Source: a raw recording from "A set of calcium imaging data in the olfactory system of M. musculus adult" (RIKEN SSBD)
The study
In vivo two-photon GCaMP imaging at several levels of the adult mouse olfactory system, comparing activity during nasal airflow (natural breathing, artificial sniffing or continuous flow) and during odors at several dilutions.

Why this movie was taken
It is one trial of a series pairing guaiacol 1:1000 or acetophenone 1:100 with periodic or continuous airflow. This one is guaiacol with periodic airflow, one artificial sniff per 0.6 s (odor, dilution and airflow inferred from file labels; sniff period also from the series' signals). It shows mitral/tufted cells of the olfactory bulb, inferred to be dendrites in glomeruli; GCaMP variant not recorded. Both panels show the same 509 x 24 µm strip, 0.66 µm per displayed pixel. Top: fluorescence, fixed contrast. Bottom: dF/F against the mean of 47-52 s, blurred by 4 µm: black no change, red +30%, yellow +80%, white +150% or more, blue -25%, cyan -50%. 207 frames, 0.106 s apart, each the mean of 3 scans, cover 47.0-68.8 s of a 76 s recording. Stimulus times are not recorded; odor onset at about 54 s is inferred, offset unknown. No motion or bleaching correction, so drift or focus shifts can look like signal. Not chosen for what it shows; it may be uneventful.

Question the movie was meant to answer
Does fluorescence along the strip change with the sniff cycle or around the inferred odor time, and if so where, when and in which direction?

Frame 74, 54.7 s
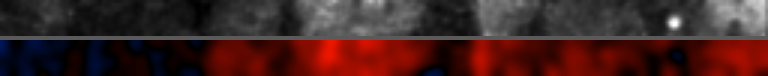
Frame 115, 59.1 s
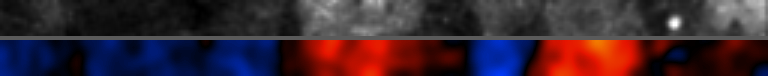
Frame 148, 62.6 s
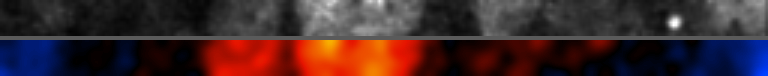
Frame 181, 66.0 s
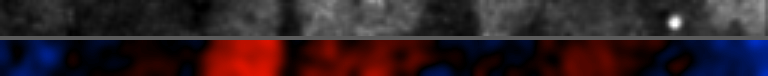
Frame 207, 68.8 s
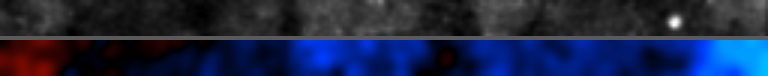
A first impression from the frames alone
Two weakly driven glomeruli switch on when the odor-driven glomerulus switches off, and stay on for seconds. Seen: at 60.7 s the broad glomerulus is near its odor peak, while the central glomerulus and patch are near or just above their mean. At 61.3 s the broad one is almost at baseline, and the other two are strongly raised across their full width with sharp edges. They remain high past 64 s, and the central one only returns to near its mean by about 66-67.5 s. During this plateau the sniff ripple is small and calcium does not fall back between sniffs, unlike before the odor. Inference: a lasting drive or disinhibition is added to the airflow input. Candidates are release from lateral inhibition, a receptor-level off response, or slow excitation that inhibition had masked. The earlier notes report the same switch in a repeat trial and under continuous airflow. In other work off responses are uncommon, so two adjacent units switching together is notable.

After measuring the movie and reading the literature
Two bulb units rise differently when guaiacol ends
In one mouse, two odor-processing units in the olfactory bulb became more active on the first puff of air after guaiacol ended, but one held a raised level for about five seconds while the other kept answering every puff more strongly.

Whether the rise at guaiacol's end depends on odor duration, and which cells cause it, cannot be tested here: every guaiacol trial has ten odor pulses, and only mitral/tufted calcium was imaged.

The switch itself is real. Mitral and tufted dendrites in this strip follow artificial sniffs, and guaiacol strongly drives the broad glomerulus. On the first sniff after its last odor response, the patch and the central glomerulus rise well above it (steps +0.61 and +0.42; sham SDs 0.03 and 0.05), with no step in the soma or the tissue between. Both periodic guaiacol trials show it (2 of 2). Periodic acetophenone gives downward steps in both units (2 of 2), which argues against a valve or motion artefact. Averaging three scans per frame leaves 5-6 samples per sniff and cannot create it.

The picture of one shared plateau is wrong. After odor the patch falls to baseline between sniffs and peaks near +0.77; its per-sniff amplitude goes from 0.45 before odor to 0.27 during and 0.75 after, and it is still raised when the excerpt ends. Under continuous airflow, in one trial, it rises only to +0.12. This looks like a larger response to airflow.

The central glomerulus is raised during odor with its ripple out of phase with the broad one (r=-0.66; +0.92 before). In the one continuous-airflow trial the first pulse produces a dip, a strong rise follows, and every pulse (10 of 10) cuts a notch. After the last pulse the signal remains at its inter-pulse level (0.69 against 0.67) and then decays. Slow excitation interrupted by odor pulses fits this.

Several measurements go against a tidy account. With periodic airflow the central plateau (0.56, 0.50) exceeds the inter-pulse maximum (0.36, 0.32), while its sniff amplitude stays low to the end, so neither lost dips nor returning airflow drive explains it fully. The patch is not reduced on the first odor sniff. After acetophenone under continuous airflow the patch rises late to +0.29 without sniff pulses. The gap region, excited rather than suppressed by acetophenone, also answers airflow more strongly afterward (2 of 2). G3 is suppressed by guaiacol but does not overshoot. Prior suppression is therefore neither sufficient for a rebound nor necessary for larger sniff responses.

Off and rebound activity lasting seconds in mouse mitral/tufted glomeruli is already published (PMC13066794); OFF cells were shown earlier to follow offset (PMC3578271). What I did not find is the contrast between airflow patterns and the two forms side by side. The source paper was not found. This is one field of view, with two periodic and one continuous guaiacol trials.

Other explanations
Sensory-neuron suppression and rebound. For: the first-pulse dip needs no prior excitation; suppressed M/T calcium nearly always matched suppressed glutamate input elsewhere (PMC8059884). Not testable here. About 0.4.

Release of lateral inhibition from the broad glomerulus alone. For: time-locked to its activity. Against as sufficient: G3 is suppressed and does not overshoot; the dark region returns to about zero in 3 s and reaches only +0.10 to +0.11 later. About 0.15.

General post-odor increase in airflow response, not needing suppression. For: after periodic acetophenone the gap region, which was strongly excited, shows larger airflow sniffs than before odor (0.23 to 0.67 and 0.19 to 0.68, 2 of 2 trials). Against as general: right, G3 and central have smaller sniffs after guaiacol. About 0.25 for patch.

Delayed odor excitation with shifted phase and no suppression. Against: dip before rise at the first pulse under continuous flow (1 trial). About 0.15 for central.

Fixed delay from odor onset. All three guaiacol trials have 10 odor pulses, so formally untested; the rise does fall on the first sniff without an odor response. About 0.05.

Valve, flow or pressure artefact. Against: downward steps at acetophenone offset in 2 of 2 periodic trials. Below 0.05.

Motion, scattered light or crosstalk. Against: stable soma, flat gap and G3, sign opposite to broad. Below 0.03.

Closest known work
PMC13066794 (passages opened), closest. Two-photon GCaMP6f imaging of M/T dendrites in mouse glomeruli with 5 s odors including acetophenone. Same: units suppressed during odor and active after it, OFF ensembles anticorrelated with ON ensembles, persistence for seconds, release of inhibition proposed, rebound excitation after suppression mentioned. Left as possibly new here: the contrast between pulsed and continuous airflow, the pulse-by-pulse phase reversal, and the separation of a steady plateau from larger sniff responses; none was in the passages read.

PMC3578271 (passages opened). OFF responses in 3% of responding juxtaglomerular cells and 2% of responding glomerular regions; changed durations show that OFF cells follow offset. Differs: synthetic dye, mainly interneurons, short pulses, no airflow manipulation in the passages read.

PMC8059884 (passages opened). Tonic and suppressive glutamate signals, some returning slowly after odor; suppression in M/T cells matched to input. Differs: no offset rebound in the passages read.

PMC6397952 (passages opened). M/T cells tuned to concentration decrements between sniffs. Differs: spiking, concentration steps.

PMC3610170 (passages opened). Apparent offset responses can come from sniff bursts in awake mice; an imposed, steady sniff period makes that unlikely here.

PMC7335155 (passages opened). Antagonism in sensory neurons with mixtures; the passages read do not address offset.

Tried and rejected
Drift, focus, duplicate frames and saturation. Light spread from the broad glomerulus (a check spatial profile; flat gap and G3). Sham-time steps as a noise control. Acetophenone trials as an odor and valve control. Raw-amplitude, per-pulse and per-sniff counts, added on re-check; these also brought out the acetophenone results that speak against airflow gating as a general rule. A shared mechanism for the two units: not favored, because mean level, phase and ripple differ. A generic rebound of every suppressed region: not supported, because G3 does not overshoot and the dark region does so only slightly and late. A further search on receptor-level inverse agonism could not be run (search limit).

